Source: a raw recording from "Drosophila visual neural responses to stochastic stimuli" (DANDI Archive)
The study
The authors alter ion channel expression in single cell types of the fruit fly motion-detection circuit and ask how the timing of excitatory and inhibitory inputs sets the speed tuning of the direction-selective cells T4 (light edges) and T5 (dark edges). T4 receives excitation from Mi1 and Tm3 and inhibition from Mi4 and the amacrine cell CT1.

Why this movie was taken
It is one of many recordings across manipulated and control flies, not chosen for what it shows. A living female Drosophila carries RNAi against the calcium channel cacophony in CT1. T4 and T5 express GCaMP6f (brighter when calcium rises), imaged in the optic lobe by two-photon at 930 nm. Left: fluorescence, fixed contrast. Right: dF/F against each pixel's 25th percentile, -42.6% (black) to +402.4% (white). The clip covers 0 to 59.69 s (raw frames 1-780 of 12762), 4 raw frames averaged per frame, about 0.31 s apart if the stated 13 Hz is right (a header says 3 Hz). Frames seem already motion-corrected, so black margins and jumps can occur; one raw frame was moved back. Smoothing 1 px. Stripes or uniform flicker are probably stray stimulus light. Scale, orientation and the stimulus shown are unknown; bleaching is uncorrected.

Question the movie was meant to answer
When, where and how strongly, if at all, does calcium change in T4 and T5 of this fly during the visual session?

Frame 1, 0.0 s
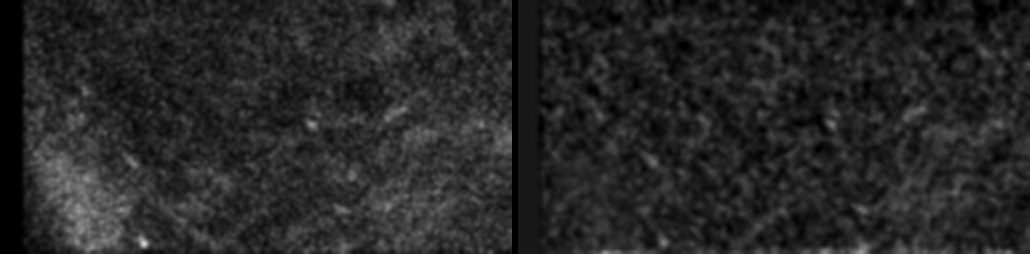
T4 and T5 neurons, the fly's first direction-selective cells, are at rest or close to it as the session opens. Each compares signals from neighbouring points of the visual field: T4 reads light edges in the medulla, T5 dark edges in the lobula, and both send axons to the lobula plate, where terminals sort into four layers by preferred direction. In T4, excitation from Mi1 and Tm3 meets inhibition from Mi4 and CT1, and their relative timing helps set which speeds drive the cell. Here RNAi targets cacophony, the main presynaptic calcium channel, in CT1, so CT1 release is probably weakened; the imaged T4 and T5 cells keep their own channels. The experiment asks how their calcium responses look with that inhibition altered.

GCaMP6f is dim through most of the neuropil, with a denser diffuse patch at one side, a fainter one opposite, and a few small bright neurite or terminal-like spots. The patches could be regions packed with labelled processes, but I can't assign layers. They barely stand out in dF/F, so their brightness mostly reflects baseline indicator rather than a calcium rise. The spots are slightly above baseline, perhaps weak local activity, though noise or small movement could do the same.

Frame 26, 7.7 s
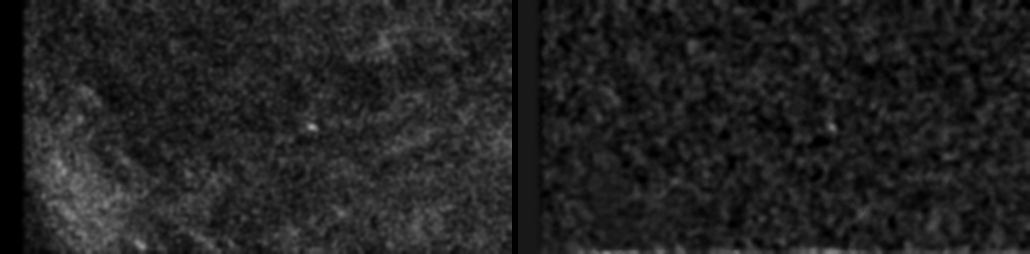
T4 and T5 stay near baseline over these eight seconds, with no sustained or shared calcium rise across the labelled neuropil. The dense patch keeps about the same GCaMP6f brightness and stays flat in dF/F, supporting the idea that it is mostly resting indicator. The faint elevation in the opposite patch is gone by about 1 s. Several other flies of this set, a control included, show a small rise in the same first second, so it may be a weak response as the session begins, though stray stimulus light could supply part of it.

A small spot beside the dense patch is bright from the start and dims to about half after 5 s, as a neurite drifting slightly out of focus would. Its flash at 3.7 s lasts one frame and comes as the image margin jumps, so a sideways slip explains it better than a calcium transient. A second spot, between the patches, fades and returns repeatedly. Quiet here says little about CT1's weakened inhibition: without effective excitation, T4 has little drive to reveal it.

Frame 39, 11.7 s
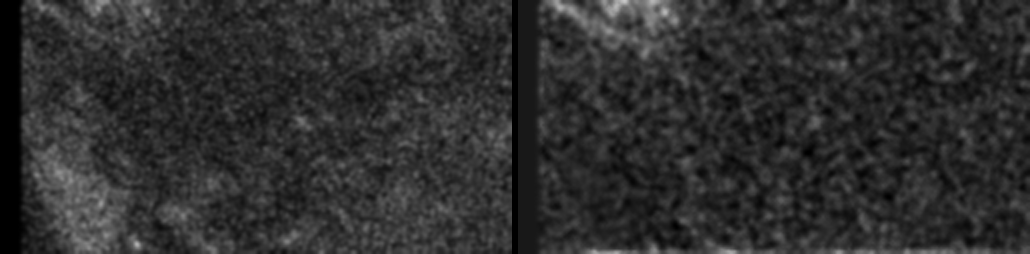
A localized group of T4/T5 processes begins a calcium response while the fly's screen is probably brightening. From about 8 s the whole field gains nearly the same amount of light in dim and heavily labelled tissue alike. Calcium would lift labelled tissue most, so this is probably stray stimulus light, and the other flies of this set, controls included, show the same rise at the same time. GCaMP6f is flat locally through 11.4 s; by 11.7 s a patch with an oblique, strand-like border has brightened at the field's edge, on the same side as the dense patch but separated from it by dim tissue. It rises in both raw fluorescence and dF/F, while the dense patch stays flat.

A moving light edge has probably reached the part of the visual field these neighbouring cells see. T4 would then be the main responder, its excitation from Mi1 and Tm3 briefly outweighing inhibition. The onset, within about 0.3 s, suits GCaMP6f. Resting structures elsewhere stay in register, so a brain shift is unlikely. Local responses begin at about 8.5-11.5 s in the other flies, so responding at all is not an effect of the CT1 knockdown.

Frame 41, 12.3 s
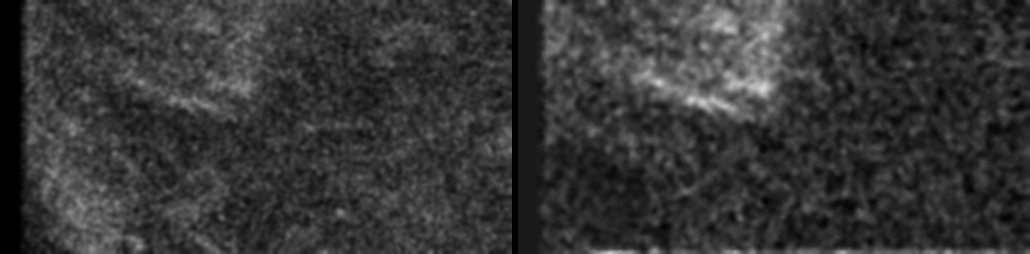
Neighbouring T4/T5 columns are being recruited in sequence, probably as a light edge crosses the part of the visual field they see. The active front advances inward and away from the dense patch's side in two steps over 0.6 s, with the brightest part by 12.3 s in oblique strands along its leading border. Columns in the medulla and lobula keep the eye's retinotopic order [PMC6338461], so a front of calcium with a band-like leading edge is what a moving edge should draw in this tissue. The region behind stays above baseline in raw fluorescence and dF/F, as expected if GCaMP6f is still decaying in columns the edge has already passed.

The dense patch and most of the field show no local rise. Resting landmarks there hold their positions to within about a pixel, which argues against a brain shift or tilt carrying a labelled layer into view. The strands could be dendrites or axon bundles of active cells; I can't tell which neuropil they lie in. T4 is the likelier source while the screen is brightening, and nothing here separates CT1's weakened inhibition from a normal response.

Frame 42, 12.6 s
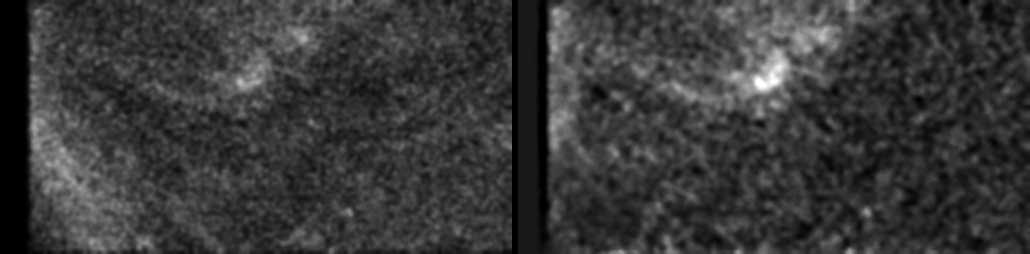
The calcium response moves on to the next T4/T5 processes, as a travelling light edge would drive them. In 0.3 s the broad active area dims, its oblique strands weaken, and a compact clump appears at the end farther from the dense patch, with a fainter one beyond it. The clump is bright in raw GCaMP6f as well as dF/F, so it is probably a group of terminals or dendrites with raised calcium. The older area still glows more weakly behind it, as decaying indicator would.

The dense patch looks more oblique and sits differently at the same moment, and a thin strip of tissue along the field's edge above it begins to rise. Resting landmarks on all sides shift sideways together by about four pixels, in step with the widening blank margin. The registration has therefore probably been pulled by the bright moving response, and the brain need not have moved or tilted. This accounts for much of the dense patch's changed outline without a change of depth. The response itself cannot yet be tied to CT1 inhibition.

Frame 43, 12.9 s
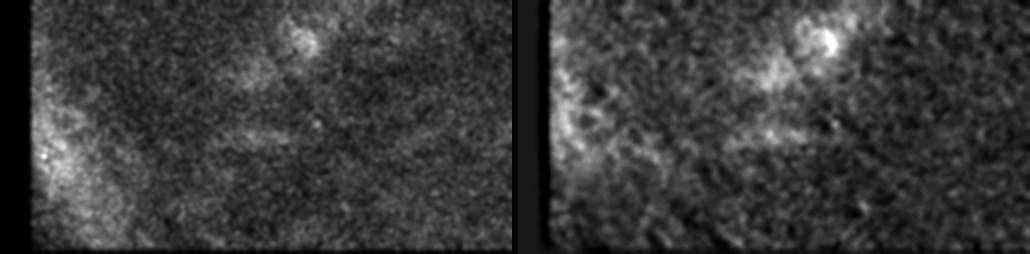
Calcium activity passes from one group of T4/T5 processes to the next, in the same direction as before. Within 0.3 s the bright clump fades where it stands, while its neighbour, farther from the dense patch and nearer the field's edge, becomes the brightest structure, as a crescent around a dimmer centre. At the same time a thin band appears farther inward and the dense patch brightens along its outer margin. One edge in the visual field can raise calcium in several places at once, because each column is represented both where T4 and T5 receive their inputs and again in the lobula plate where their axons end.

The fall in the first clump is steep, but GCaMP6f measured in the test tube loses its signal at 1-5 per second, a half-time of roughly 0.1-0.7 s [PMC5138832], so it can follow a drop this fast. Resting landmarks still share the sideways registration shift and stay recognisable, so tissue passing through focus is not needed to explain the band and dense patch. The crescent could be cytoplasm around a nucleus or a curved bundle of neurites. Nothing here can be assigned to weakened CT1 inhibition.

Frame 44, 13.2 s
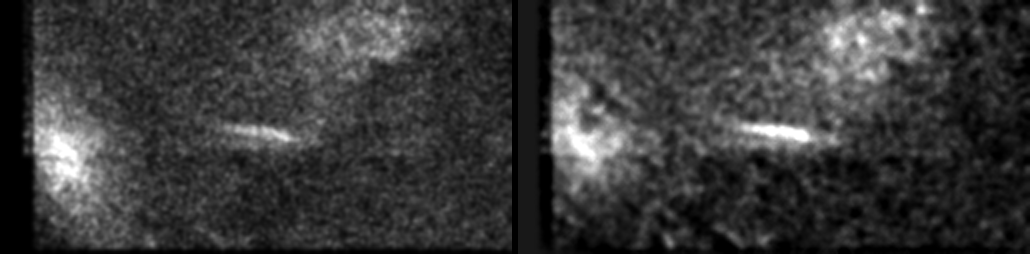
The response is now strong in three places at once, as expected when one edge drives the same columns at several stages of the T4/T5 pathway. The faint inward band of 12.9 s becomes a bright, slightly oblique streak at almost the same place, more than doubling within 0.3 s. A neurite bundle or a thin sheet of processes with rising calcium would look like this. It is bright in raw GCaMP6f fluorescence, so its large dF/F is not just a low-baseline effect.

The dense patch, so far mostly resting indicator, also rises, with a compact bright core about 1.4 times its earlier level. The crescent gives way to a broad, mottled patch farther from the dense patch, continuing the direction of travel. Registration is still displaced and probably jumps within this frame, which blurs the resting landmarks and may sharpen or smear outlines. It cannot by itself create this much extra signal in the dense patch.

T4 is the likelier source while the screen is brightening, but T4 and T5 share the indicator. The size of the response cannot be compared with normal inhibition from this fly alone.

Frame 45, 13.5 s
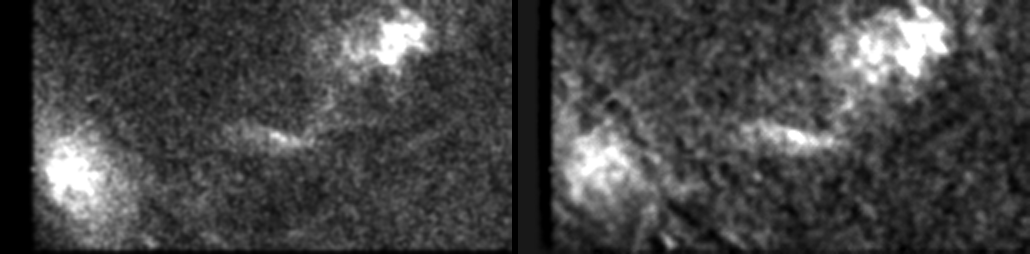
The calcium response reaches its strongest point so far, with two well-separated groups of T4/T5 processes driven together. The dense patch climbs to about two and a half times its resting GCaMP6f signal, around a rounded bright core. Opposite it, within the same 0.3 s, the mottled patch gives way to an intensely bright, lobed cluster, with smaller spots beside it. The cluster reaches the top of the dF/F scale, about 400%, so its true peak is hidden. Its lumpy outline would suit a group of terminals or dendrites, though I can't say which.

The streak loses about a third of its signal, and a faint strand rises between it and the cluster, so activity is still moving away from the dense patch's side. The rise in one place and decline in another fit an edge leaving some columns as it enters others. The resting landmarks remain displaced sideways as a group, as expected from misregistration rather than tilt.

Strong activity here shows that T4/T5 still respond vigorously with CT1's release probably weakened. Whether the response is larger, longer or less selective than normal cannot be read from one sweep.

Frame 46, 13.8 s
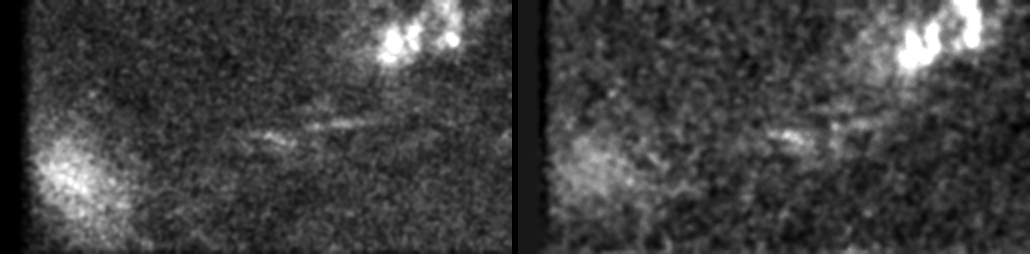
T4/T5 activity moves on toward the side opposite the dense patch while the processes driven earlier begin to recover. The dense patch loses about a quarter of its added GCaMP6f signal in 0.3 s and softens without changing place, as calcium falling in its processes would look. Its dF/F drops with it, but it remains clearly above rest. The streak also halves.

A thin straight process beyond the streak's outer end, perhaps a neurite or bundle, now stands out at nearly three times its resting level. It lies in this plane at rest, but the gain, visible also in dF/F, suggests that calcium has risen there in turn. The lobed cluster opposite resolves into a forked clump and a separate bright body nearer the field's edge, possibly large terminals or cell bodies, and the outer one is the part still gaining.

This order, with dense patch and streak past their peak as the thin process and outer body reach theirs, is what an edge sweeping over a retinotopic map would give. Registration is still offset sideways, which shifts outlines but not this sequence. No CT1 effect can be read.

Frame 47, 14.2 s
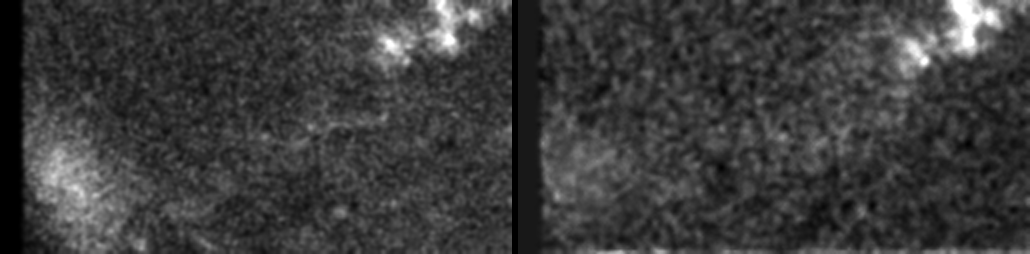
The driven T4/T5 processes are recovering in the order in which they were activated, leaving the outermost group the brightest. The dense patch loses about half of its remaining added GCaMP6f signal in 0.3 s and spreads back toward its broad resting outline, with only weak dF/F left. The inward streak has nearly gone, and the thin process beyond it dims but is still above its resting level.

The forked clump also drops to about half at nearly the same place, breaking into a few small spots. Its neighbour at the field's edge stays bright and now extends outward as linked lobes, which looks more like branching neurites or terminals than cell bodies. Calcium decaying in one group while it persists in the next gives this contrast naturally if an edge has moved on across the visual field.

The resting landmarks have returned to within about a pixel or two of their usual positions. Their return is sideways and shared, so the fading is not a structure slipping out of focus. The remaining activity is that of a normal-looking passing response; no CT1 effect can be read.

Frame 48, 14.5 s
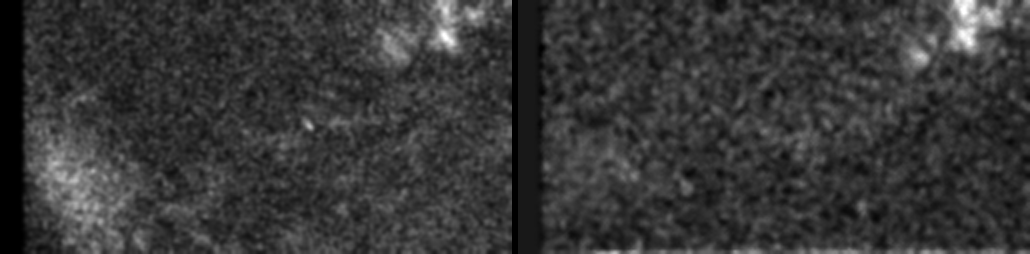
The T4/T5 response is now confined mostly to its last-recruited outer group. The inner clump loses about half of its remaining GCaMP6f elevation within 0.3 s: its sharp bright spot disappears and a softer, rounded patch remains at nearly the same place. Successive halvings in place suit calcium that has stopped being driven and an indicator that decays on this time scale. Part of this patch is visible in raw fluorescence at rest too, so some of what remains is resting indicator.

The outer linked lobes keep their layout and lose about a quarter of their average signal, so they lag the inner clump by about 0.3 s. The lag is what one expects if an edge left their part of the visual field later. The dense patch is almost flat in dF/F. The thin process breaks up to leave a small spot as it returns toward rest.

Resting structures are back in register, so these changes are unlikely to come from the tissue moving. Nothing here says whether CT1's weakened inhibition prolongs the response, because normal decay would look much the same.

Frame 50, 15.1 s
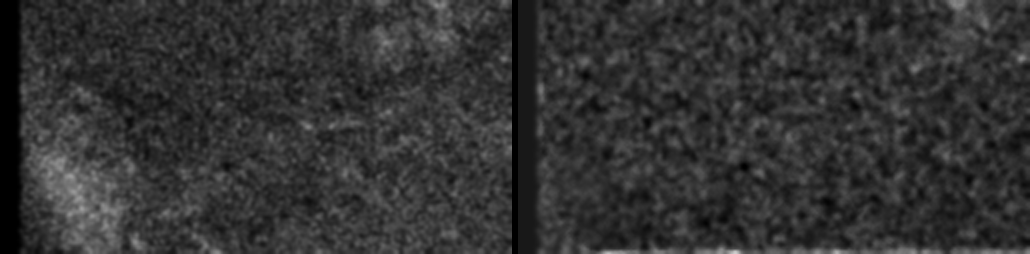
The T4/T5 calcium response ends, about 3.5 s after it began. The outer lobes dim strongly by 14.8 s at the same place and are almost flat in dF/F by 15.1 s. What remains there is a soft, faint patch in raw fluorescence, much like the one at the start of the session, so it is probably resting indicator.

The lobes lose most of their signal in place over 0.6 s, within the range GCaMP6f can follow [PMC5138832]. The dense patch and the inner clump decayed in the same smooth way slightly earlier, and the thin process is back near its resting level. Resting landmarks do not move during this fade, so decay after an edge has passed explains it better than a brain returning to its plane.

The stray light stays above its level before the response began, so the screen has probably remained bright. T4 and T5 therefore fall silent while light persists, as cells that report moving edges and not steady brightness should. Nothing here measures CT1's weakened inhibition.

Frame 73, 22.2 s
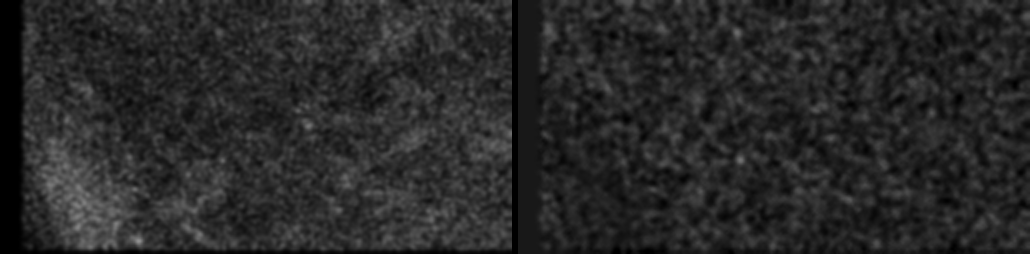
T4 and T5 are quiet again, with no calcium rise visible in any part of the labelled neuropil over these seven seconds. The outer group that had been so bright stays at its soft resting level after 15.1 s, without a second rise, and the thin process and small spot near the middle only flicker in raw fluorescence. The stray stimulus light stays high until about 20 s, so the cells are silent although the screen is probably still bright. Motion detectors need a moving edge, and steady light gives them little to compare.

The dense patch keeps its oblique shape, and its dF/F sits a little below its surroundings from about 17.5 s. The added stray light explains this: the same offset is a larger fraction of a dim baseline than of a bright one. The patch's own signal above background hardly changes, so a fall in resting calcium is not needed. From about 20.5 s the light begins to fall across the whole field, in the other flies as well, which probably marks the start of a darkening phase. No local response has followed yet, and this quiet says nothing about CT1.

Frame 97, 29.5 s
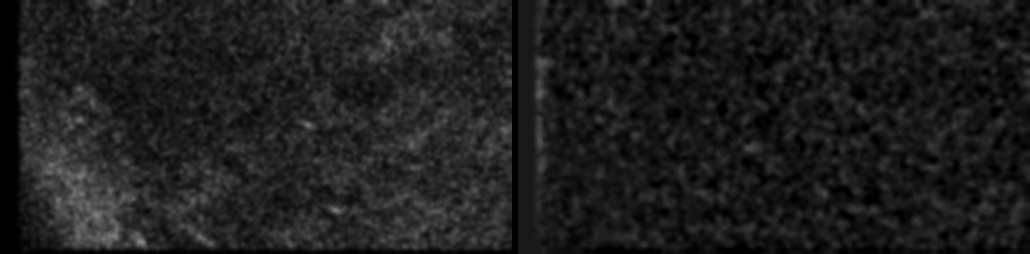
T4 and T5 processes give a second, weaker calcium response as the screen probably darkens, so T5 is now the likelier responder. By 23.4 s two thin oblique strands, probably neurites or a small bundle, stand out beside the dense patch in raw GCaMP6f and dF/F. By 24.0-24.6 s a diffuse band with a similar slant is raised mid-field. From 24.9 to 26.5 s fainter patches appear progressively farther from the dense patch, and by 27.1 s dF/F is flat. Activity thus travels in the same general direction as in the first response, as it would if a dark edge crossed the visual field along the same path.

Other flies of this set, controls included, respond within the same few seconds. The resting landmarks shift sideways by two to three pixels near 24.6-25.2 s, together with the image margin, so registration is again slightly displaced, but this is smaller than the travel of the activity. The dense patch shows no clear rise.

From about 28 s the stray light is low and the cells are silent. CT1 contacts T5 as well as T4 [PMC6338461], so its knockdown could alter this response too, but one weak sweep cannot show that.

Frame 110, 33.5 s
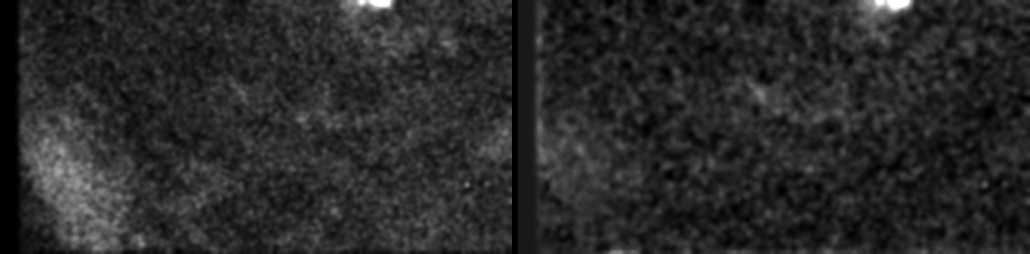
T4 and T5 stay near baseline until about 32.9 s, then a third calcium response starts as the stray stimulus light begins to climb again, probably with a new light edge. T4 is therefore the likelier responder. At 33.2 s a mid-field strand brightens near the thin resting process, and by 33.5 s a compact, intensely bright body stands at the field's edge, near the fainter patch opposite the dense one. It is far above its earlier level in raw GCaMP6f and dF/F, so it is probably a large terminal, neurite bundle or cell body with raised calcium.

The dense patch rises in the same step to nearly one and a half times its earlier signal, with a modest dF/F gain. The first response built up from the dense patch's side of the field edge; this one begins opposite, which would fit an edge arriving from another direction.

The short strands and small spots beside the dense patch are faint in this one noisy frame, but resting landmarks keep their positions and remain recognisable, so the tissue has not clearly moved. Other flies, controls included, respond within about a second of this moment, so no CT1 effect can be read.

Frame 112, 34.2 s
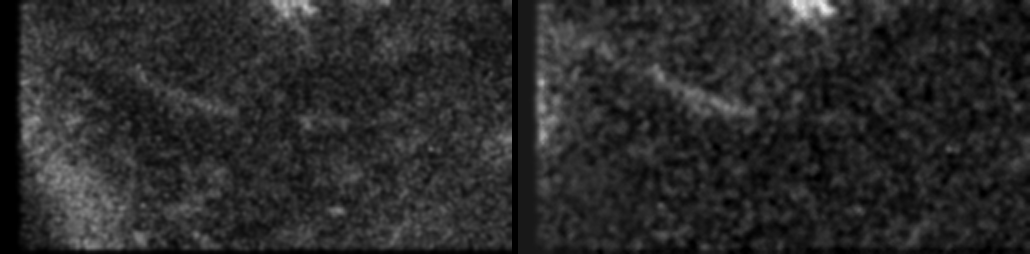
The T4/T5 response sweeps back across the labelled tissue, toward the dense patch's side. By 33.8 s the intense body at the field's edge has shrunk beside a mottled glow that extends along the edge, and by 34.2 s the original site is nearly dark while a bright clump has appeared nearer the dense patch. Activity in the first response travelled along this edge the other way, so the order of recruitment has reversed. A light edge moving in the opposite direction over a retinotopic map would do this.

The faint mid-field strand broadens into a diffuse band, then becomes a thin oblique streak closer to the dense patch, keeping pace with the edge clump. It could be a neurite bundle or a sheet of processes at another stage of the same columns' pathway. The dense patch is already losing its dF/F gain, while tissue along the field's edge above it rises modestly.

Resting landmarks stay in register throughout, so displacement does not explain the travel. The reversed order shows that the same piece of tissue answers a second stimulus, but not whether CT1's weakened inhibition changes its directional preference.

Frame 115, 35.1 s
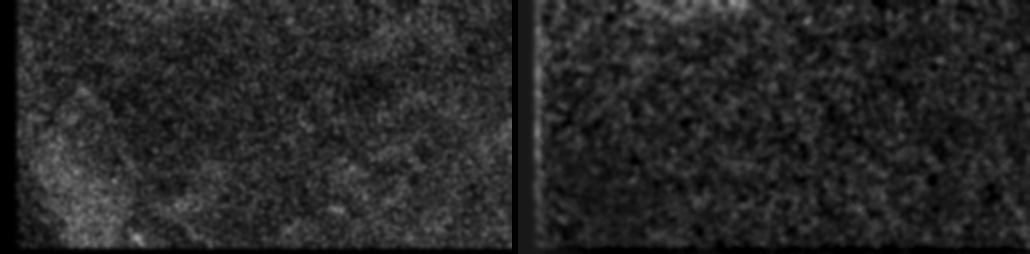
The third response finishes its sweep and T4/T5 return nearly to rest within 0.9 s. The edge clump loses most of its GCaMP6f signal by 34.5 s. A smaller bright spot appears farther along the same edge, nearer the dense patch, at 34.8 s, and by 35.1 s only a weak dF/F elevation remains, farther along again. Together with 33.5-34.2 s this is a steady march of activity toward the dense patch's side, as columns are reached one after another by an edge. The oblique streak blurs and fades almost in place over about 0.6 s, slow enough for calcium decay in GCaMP6f.

The small resting spots near the dense patch and mid-field stay put throughout, so the tissue has not shifted. The dense patch keeps its strong baseline and is flat in dF/F. The bright margin above it was probably partly a registration artefact, since it narrows to a straight line there.

The whole response lasted about 2 s, shorter than the first. With the stimulus speed unknown and part of the active tissue at the image border, that difference cannot be read as an effect of CT1.

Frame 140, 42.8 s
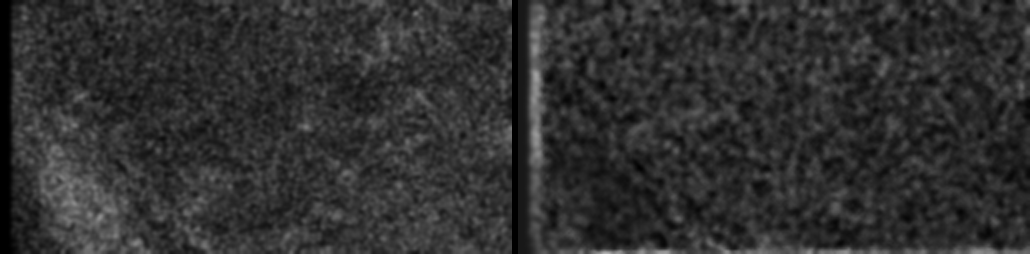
T4 and T5 are quiet again for nearly eight seconds, with no lasting or shared calcium rise in the labelled neuropil. The weak dF/F elevation left at the field's edge after the third response is gone by 36.3 s and does not return. The field as a whole brightens until about 38 s and then stays there, but equally in dim and bright tissue, so this is probably stray light from a screen that has become bright and remains so. As after the first response, steady light leaves these motion detectors silent.

The short oblique strands beside the dense patch, probably neurites, are clear in raw GCaMP6f from 36.3 to 38.8 s and then fade, with little matching dF/F change; small focal drift, noise or the added light could all do this. The dense patch keeps its slanted shape and its own signal, and sits slightly below its surroundings in dF/F because the same offset counts for more over a dim baseline. The bright line along the image border is a registration effect, not active tissue.

Silence under steady light is expected with or without CT1's inhibition, so it does not test the knockdown.

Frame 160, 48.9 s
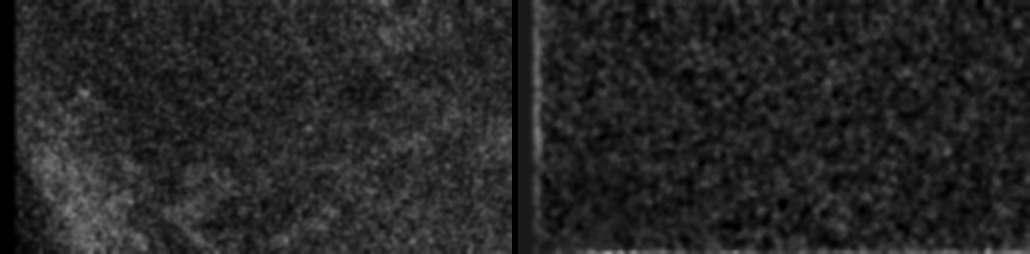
T4 and T5 give a fourth, brief calcium response, close to the time the screen probably starts to darken, so T5 is the likelier responder. At 45.2 s a curved strand lights up near the field's edge, opposite the dense patch. At 45.5 s it has faded, and a compact spot mid-field is the brightest structure, with a diffuse glow at the far border. By 45.8 s an oblique strand, probably a neurite bundle, remains, and fainter activity then drifts toward the dense patch. At 47.7 s the short strands beside that patch brighten, with a modest dF/F rise that is gone by 48.3 s.

These strands opened the second response, near 23.4 s, and now close this one, so the order has reversed, as for a dark edge crossing the other way. Other flies, controls included, respond between about 45 and 47.5 s. The stray light falls from about 46.5 s in all tissue alike.

At 43.7 s the image itself slips and blurs without any such pattern, which shows what movement alone looks like here. The dense patch stays flat. No CT1 effect can be read from one weak sweep.

